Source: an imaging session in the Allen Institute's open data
# Deep visual cortex keeps naming the picture at rest, but its emphasis on change fades

Halfway through this session the mouse gave up. For 32 minutes she had watched flashing pictures and licked for water when one picture replaced another. Then she stopped answering, and spent the remaining time alternately running and sitting still while the pictures carried on. The same excitatory neurons, deep in primary visual cortex, therefore met the same eight pictures in three states: working, running idly and resting.

The cells identified the picture well in all three. What faded was their emphasis on change. A new picture drew 2.8 times the activity of an average repeat while the mouse worked, 1.7 times while she ran idly, and 1.1 times while she rested. The extra response to change is usually explained by adaptation, a passive weakening of whatever has just been used. Here it varied with the animal's state. It also carried a memory lasting minutes, and its size did not predict whether she would lick.

## The circuit and the experiment

Primary visual cortex receives the eye's signals through the thalamus. Its excitatory cells each respond to particular patterns in a small part of the visual field. Local inhibitory cells, and inputs that report movement and arousal, set how strongly they respond. The cells studied here lay 375 µm below the surface, probably near the top of layer 5, a layer that sends the cortex's results to other areas and to structures below it.

The mouse, a 145-day-old female, made the calcium indicator GCaMP6f in her excitatory neurons. A two-photon microscope followed 143 cell outlines in a patch about 350 by 400 µm, 31 times a second. "Activity" below means firing inferred from rises in calcium, and a "response" is that activity in roughly the first third of a second of a flash.

Each picture appeared for 250 ms, followed by 500 ms of grey, and repeated until it changed. A lick 150 to 750 ms after a change earned water. Licking too early postponed the change, which happened nearly 300 times while she worked. Occasionally a repeat was omitted. The mouse had trained on other pictures, and this was her fourth session with this set. She caught 69 of 103 changes in the first 32 minutes, with a median delay of 560 ms, and none of the remaining 153. Grey screen came before and after the task, and a short film closed the session.

All measurements below come from this one session. Other work is identified as such, and the mechanisms are interpretations, since no inhibitory cells or inputs were recorded.

## The response to change depends on state

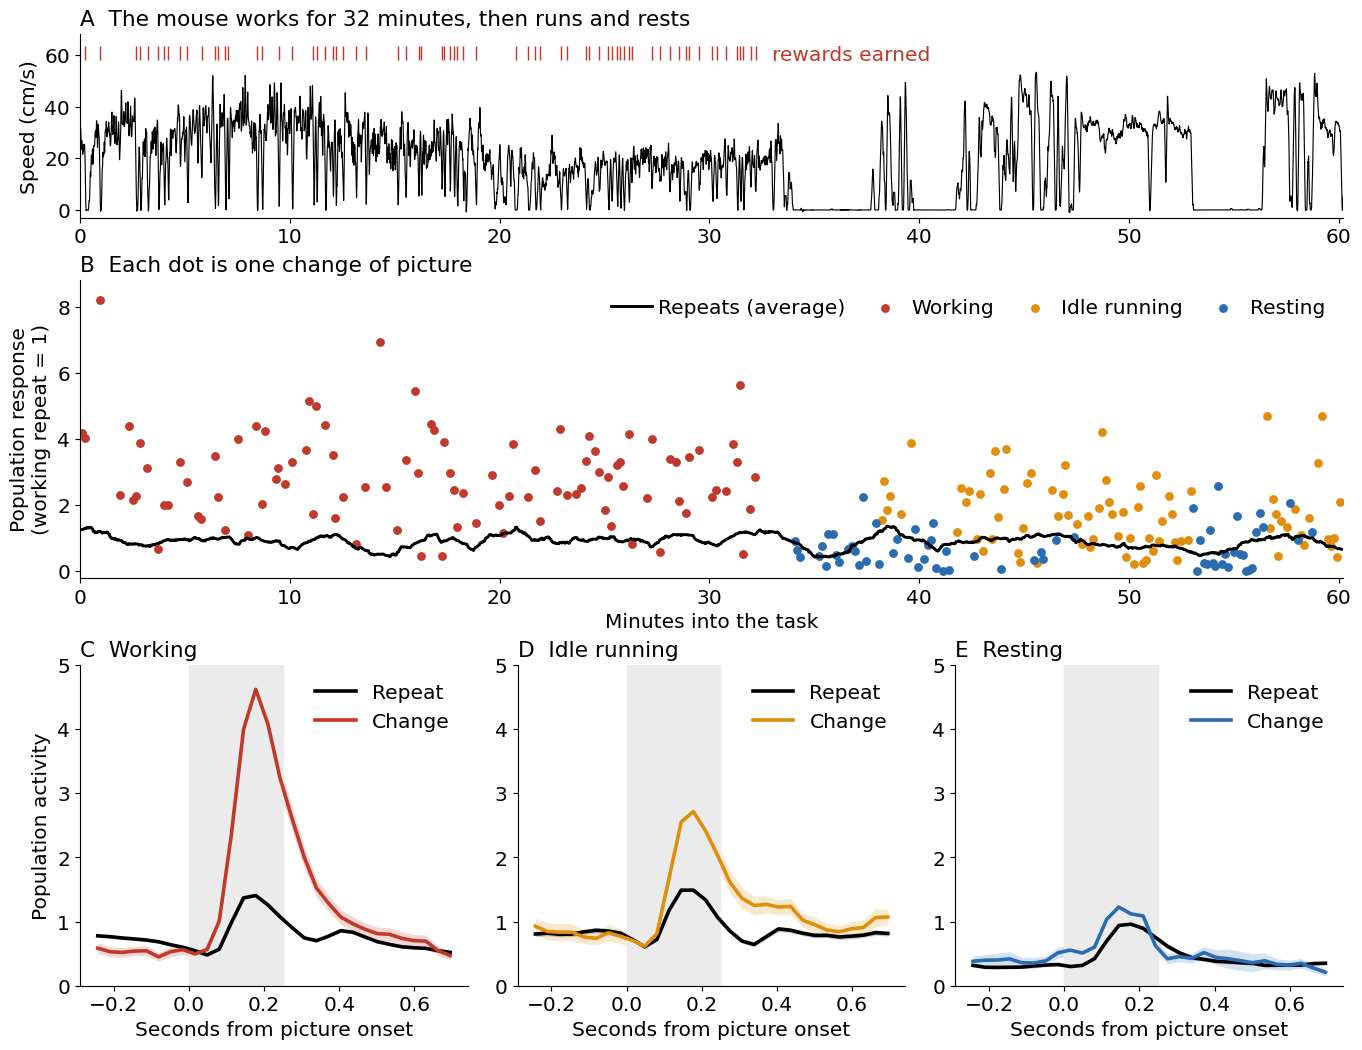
*Behaviour and population responses across the hour. Shaded bands in this and later figures mark when a picture was on the screen.*

The cells began to respond about 80 ms after a picture appeared and peaked near 180 ms. In the working mouse, a repeat activated about 6 cells and a change about 17. The response to a change was 2.8 times that to a repeat (95% interval 2.5 to 3.1), and all eight pictures showed the boost. It mostly amplified the picture's usual pattern: the patterns for a change and for a repeat of the same picture correlated at 0.90.

During idle running, repeats drew about the same response as before, 1.05 times the working level. Changes drew much less, and the ratio fell to 1.7 (1.5 to 2.0). Too little movement or arousal is an unlikely explanation, because the idle mouse ran faster, 34 against 24 cm/s, and her pupil was 11% wider. Part of the difference arose because the working mouse's early licks prolonged each series of repeats, over which the cells kept adapting. Against only the fifth to twelfth flashes of a picture, the working ratio was 2.4, while the idle ratio stayed near 1.7.

At rest, the response to repeats fell by a third relative to idle running, and the response to changes fell by more than half. The ratio was 1.1 (0.8 to 1.4). A modest boost survived in the number of active cells, which was 1.5 times as large for a change, against 3 times during work. And the cells were still seeing. Their pattern of fluorescence identified the picture on 83% of held-out resting repeats, against more than 99% during movement and 12.5% by chance.

The decline at rest was reversible. It occurred in each of three long rests, and the boost came back with sustained running, so fading of the indicator cannot explain it. The order of the three states held with the ten most active cells left out. It also held on a conservative measure, which removes all fluorescence shared with the surrounding tissue and gives smaller ratios of 1.6, 1.3 and 0.9. Wandering eyes may have contributed at rest, however. With gaze matched, the working ratio was unchanged, but the 16 remaining resting changes gave about 1.5, close to the 1.6 of idle running.

The step from working to idle running is harder to interpret. The mouse quit only once, so lost interest, quenched thirst and growing familiarity with the pictures all came together. Pictures also returned sooner once she stopped postponing the changes, which accounts for about a fifth of the drop in the change response. Allowing for a steady decline over the hour removes about two-thirds of the remainder and leaves it statistically uncertain.

Other work has shown that model synapses which weaken with use can reproduce the change response in this task (Hu and colleagues, 2021, PLoS Computational Biology). Weakening followed by a fixed amplification would keep the ratio constant, which it was not. One guess is that the active cortex has more recurrent excitation available, so that a fresh input recruits extra cells while an adapted input falls short. VIP interneurons, which release excitatory cells from inhibition, could open that gate. In the upper layers they are known to be driven by unfamiliar pictures (Garrett and colleagues, 2020, eLife).

## The cells remember a picture for minutes

The task asks the mouse to remember a picture for only half a second. The cells kept a much longer record: the longer a picture had been away, the more strongly they answered its return.

In the working mouse, a picture last seen within the past minute drew about 2.4 times the repeat response. One absent for more than two minutes drew 3.2 times. During idle running the response rose from 1.5, for absences under 30 seconds, to 2.1 for those over two minutes. Across 170 changes during movement, each doubling of the absence added 0.27 ± 0.05 of a repeat response (mean and standard error), after allowing for picture, state, speed and time in the session. The conservative measure showed a smaller effect in the same direction.

The memory belonged to the returning picture. The number of times the outgoing picture had repeated made no detectable difference. The effect was strongest on the first flash and about a quarter as large over the next four, and it was undetectable at rest.

The change response therefore seems to grade how long it has been since these cells last saw this picture. The likely mechanism is a slowly recovering form of adaptation in the pathways that each picture uses, surviving the other pictures shown in between. Picture-specific repetition effects lasting minutes are known from monkey visual cortex (Peter and colleagues, 2021, Cell Reports). Whether the slow component here arises locally or is inherited is unknown.

## The size of the response does not predict the lick

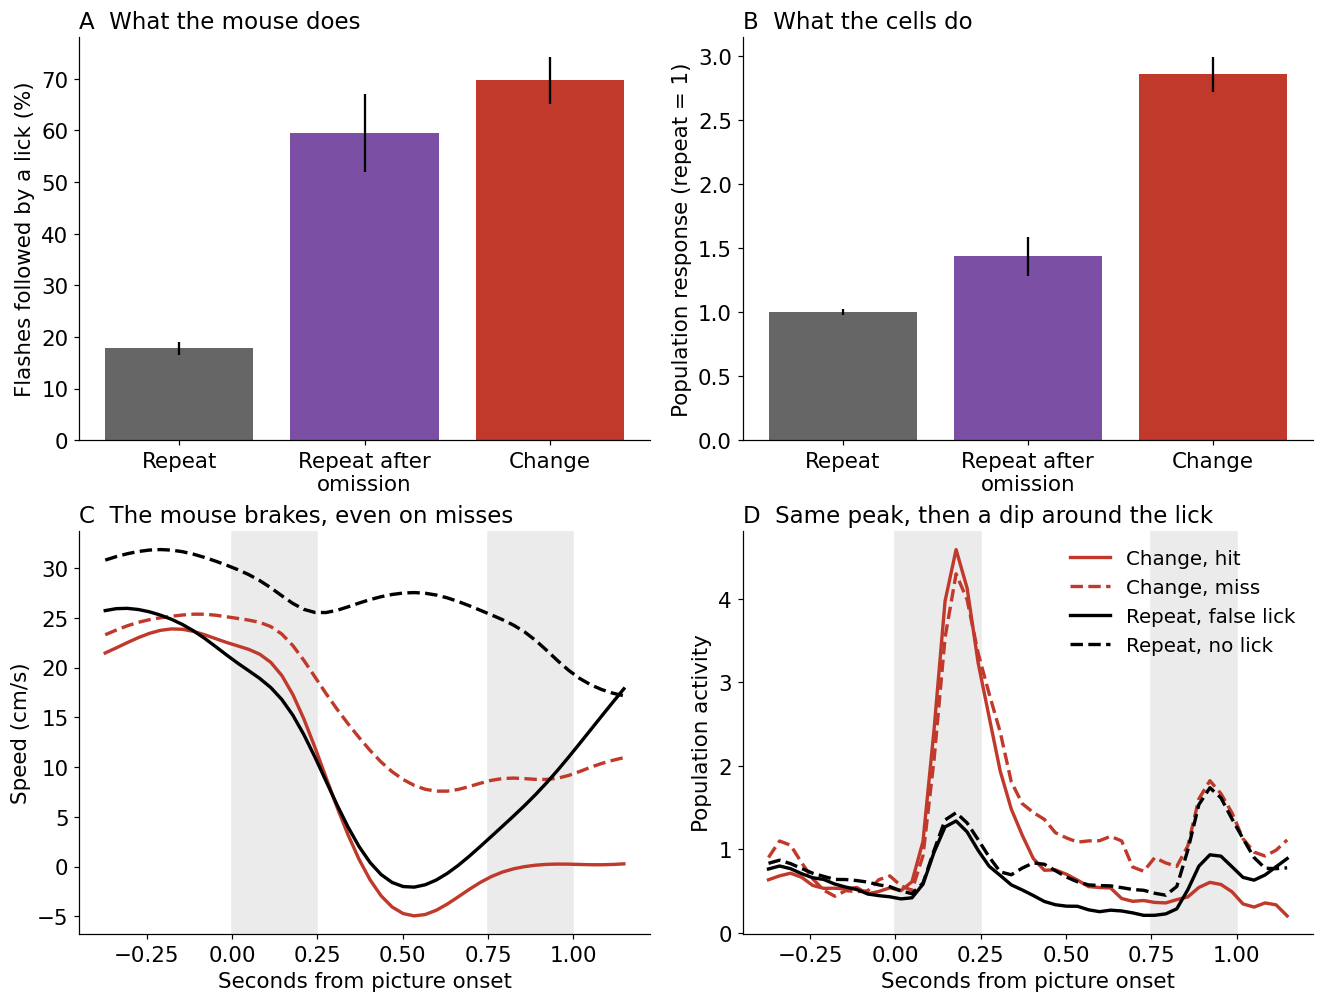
*The working period, using flashes with no lick in the preceding two seconds. Error bars are standard errors.*

If the mouse licked whenever these cells were unusually active, misses should have weak responses and false licks strong ones. Neither was true. Changes followed by a timely lick drew 2.84 times the repeat response, and those without one drew 2.82 times. Repeats that provoked a false lick drew 0.94, against 1.01 for repeats she let pass.

Her legs explain part of this. The working mouse ran between licks and braked to make them. She cut her speed by more than half on every hit that began at a run. She also did so on 20 of 29 such misses, but on only 8% of repeats without a lick. In 15 of all 34 misses a lick came within a second, just too late. Many misses were thus changes she had noticed. Once she had quit, she braked for fewer than one change in ten, about as rarely as for repeats.

Omissions are harder to explain. The mouse almost never licked during the empty slot (1 of 35). When the same picture came back, she licked on 25 of 42 occasions, or 60%. That is close to the 70% for real changes and far above the 18% for ordinary repeats. The cells did not treat the returning picture as a change. Its response was 1.4 times the average repeat, and no larger than the response to the flash just before the omission.

Licking after omissions is a known habit in this task, and the weakening-synapse model reproduces it, because the pause lets synapses recover (Hu and colleagues, 2021). In this patch, recovery supplied roughly a quarter of the change boost, if any, while the mouse behaved almost as if the picture had changed. Her decision may draw on something else as well, perhaps cells in other layers or areas that recover faster, or a signal that the rhythm has been broken.

## The circuit goes quiet as she stops to lick

No cell significantly raised its activity in the third of a second before a false lick, once its usual picture response was accounted for. Nine cells lowered theirs. The population was only slightly subdued while the mouse braked. It fell steeply from about 100 ms before the tongue reached the spout, when she had already stopped, and was quietest 100 to 400 ms afterwards.

In the grey gap surrounding a false lick, activity was 47% of its level on trials without one. The next flash drew only 72% of its usual response. Drinking went with a deeper lull: the four flashes after a rewarded change drew about a quarter of the activity that followed a missed change.

Stopping accounts for at least part of this, since braking without a lick lowered gap activity to about 60% while she worked and 70% after she quit. The simplest reading is that the drive associated with running is withdrawn within a fraction of a second, so that the quiet is a consequence of the action already under way. The brain also shifted by 2 to 3 µm at these moments, which may add to the measured dip.

The clearer early sign of a false lick was in the legs. She was already slower when the flash began, at 22 against 31 cm/s. Her speed beforehand predicted false licks with a score of 0.72, where 0.5 is chance and 1 is perfect. The cells' activity before the flash scored only 0.58.

## Running favours some cells, and long rests end in a surge

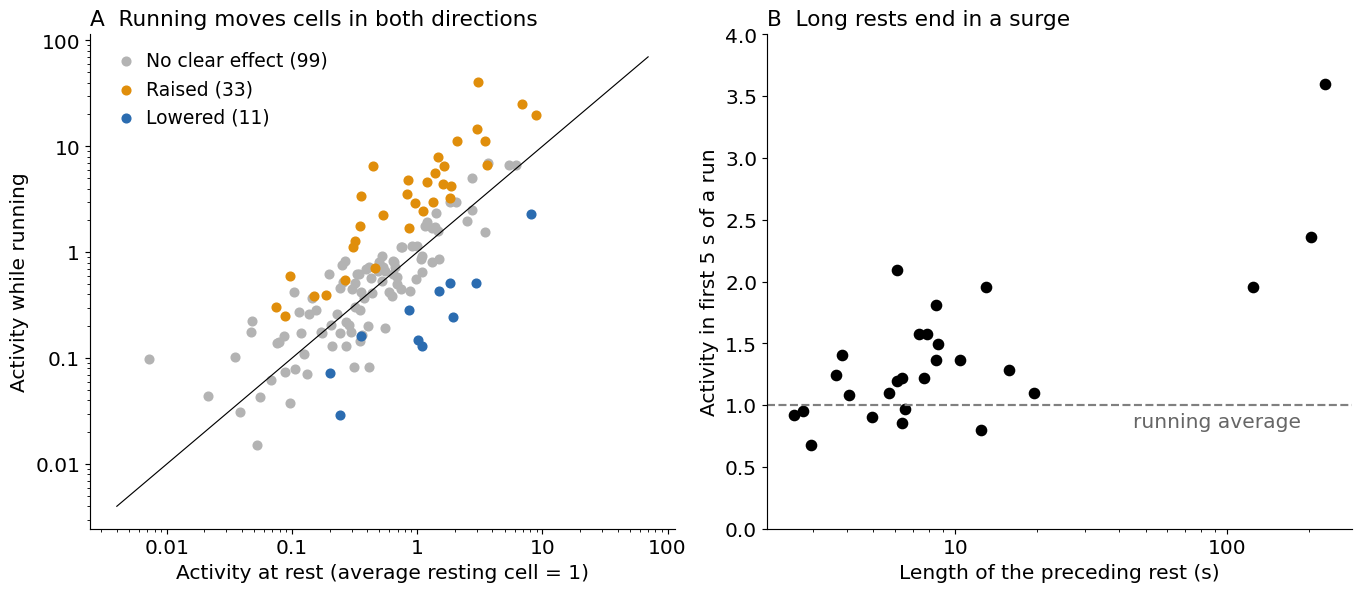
*The period after the mouse quit. Each dot is a cell in A, where cells silent in either state are not drawn, and the start of a run in B.*

After the mouse quit, running could be compared with rest almost free of licking. Counting flashes and gaps together, running and the arousal that came with it doubled total activity, but did not treat cells alike. Running raised 33 cells (23%), by a median factor of 3.7. It lowered 11 cells (8%), to a median of 28% of their resting activity. Chance would produce no more than about seven such cells in all. On the later grey screen, running again raised 24 of the 33, so part of the increase needs no picture. Only 7 of the 11 fell again, no more than chance would give.

The gain on repeats was concentrated in a few cells. Ten cells produced about half of all activity during flashes. Among the others, rises and falls roughly cancelled in the summed response to repeats, although running still raised the response to changes about 1.7-fold. For the quieter majority, taken together, running mattered most when the picture was new.

The start of a run also reflected the rest before it. After the three rests lasting two to four minutes, activity in the first five seconds reached 2.0, 2.4 and 3.6 times the running average. After 24 pauses of under 30 seconds, the median was 1.2. Speed does not explain the surges, since those three runs began slowly, at 9 to 24 cm/s. Each began within a second of a change of picture, but the surges remained with those flashes left out. The pupil widened by 16 to 22% each time. A fourth long rest, on the grey screen, ended in a 2.2-fold surge.

Running is known to increase visual responses. It also activates several classes of inhibitory cell (Pakan and colleagues, 2016, eLife), so a different balance of excitation and inhibition onto each cell could explain the two directions. The surge may reflect a burst of acetylcholine or noradrenaline reaching a circuit that has recovered during rest. That is a guess based on four events.

## A few scattered cells carry each picture

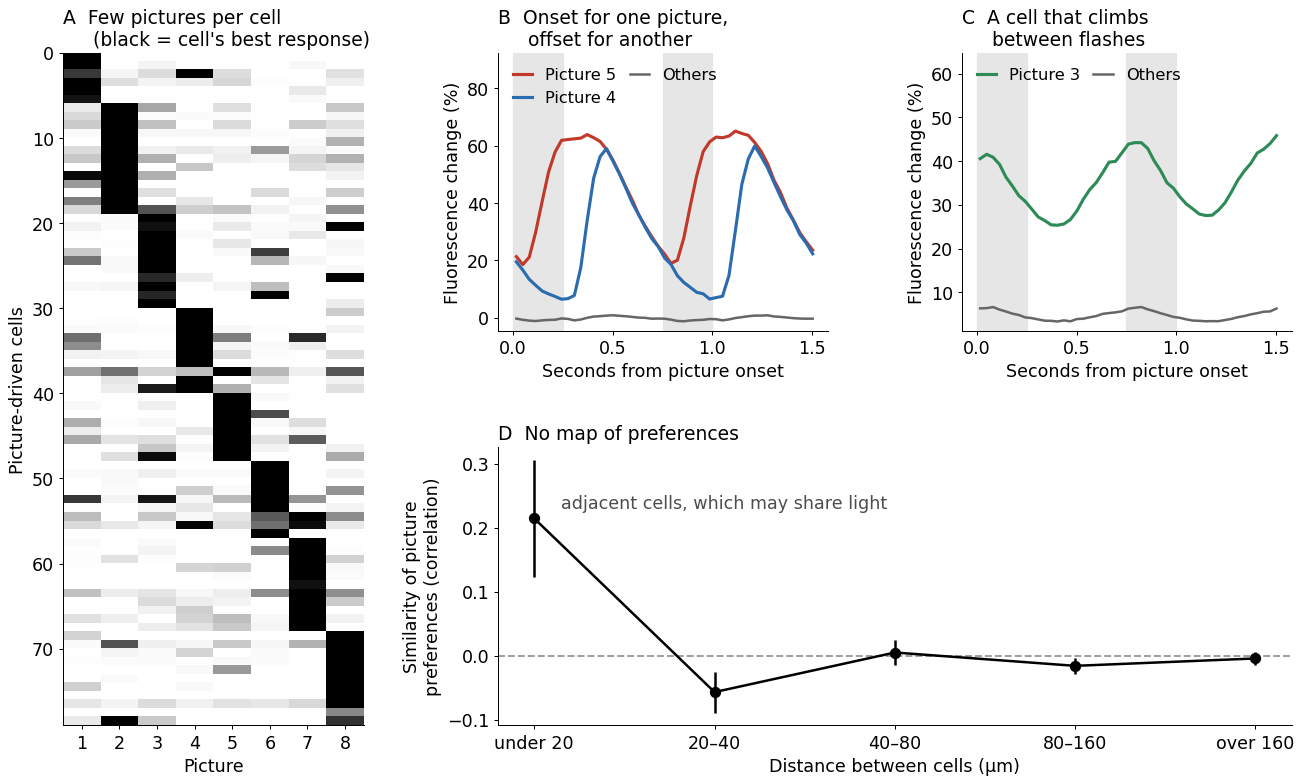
*In A, cells are ordered using half the trials and displayed using the other half. B and C show two example cells.*

On the conservative measure, pictures clearly drove 79 of the 143 cells (55%). Of these, 40 answered just one picture and 22 answered two, and 71 had the same favourite in separate halves of the trials. Each picture drove 15 to 23 cells, and its five strongest cells supplied 41 to 75% of the activity. Many of the other 64 cells were visual too: 31 responded reliably to the closing film, and about twenty were most active between flashes.

Position said almost nothing about preference. Beyond 20 µm, the correlation between two cells' picture preferences averaged −0.01 and had no trend with distance. Adjacent cells were more alike, at 0.21, but they can share light, and some pairs were probably parts of one neuron.

Apart from these adjacent pairs, shared preference mattered more than proximity. Cells with the same favourite fluctuated together from flash to flash with a correlation of 0.05, even when more than 160 µm apart. Cells with different favourites correlated at 0.02. This fits the established view of mouse visual cortex as intermingled groups of cells that share inputs or connections according to what they respond to.

## Other cells are most active between pictures

The grey gaps were not silent. Twenty-seven cells (19%) were more active between flashes than during them, and they supplied 29% of all activity in the session. Twenty of them had gap activity that depended reproducibly on which picture was being shown.

Gap activity took at least two forms. Some cells fired sharply when a picture disappeared. The cell in panel B above responded to the arrival of one picture and, about equally, to the departure of another. Other cells, like the one in panel C, declined during each flash and climbed again until the next.

This activity held a weak trace of the picture. In the last quarter-second of the gap, the population's inferred firing identified the preceding picture 31% of the time, against 12% with shuffled labels and 88% for the same measure during the flash. The gap cells alone reached 28%, so the trace is unlikely to be just leftover calcium in flash-driven cells. By the end of an omitted flash's slot, accuracy was 18%, barely distinguishable from chance. The omission itself evoked no population burst.

The sharp responses probably arise because removing a picture reverses local contrast, which suits some receptive fields. The slow climbs could be release from picture-specific inhibition. Neither requires a prediction of the next flash. Whether the mouse uses this trace, pooled over many more cells, to remember the picture is unknown.

## What this patch contributes

In this mouse, deep visual cortex supplied a sparse, dependable label for the picture on the screen. The strength of that label varied with how long the picture had been absent and with what the animal was doing. A circuit downstream could have read the picture's identity from these cells in any state, but their total activity was a good sign of change only while the mouse was active, and best while she worked. Separating motivation from elapsed time would take an animal that quits and then returns to the task, which this one never did.

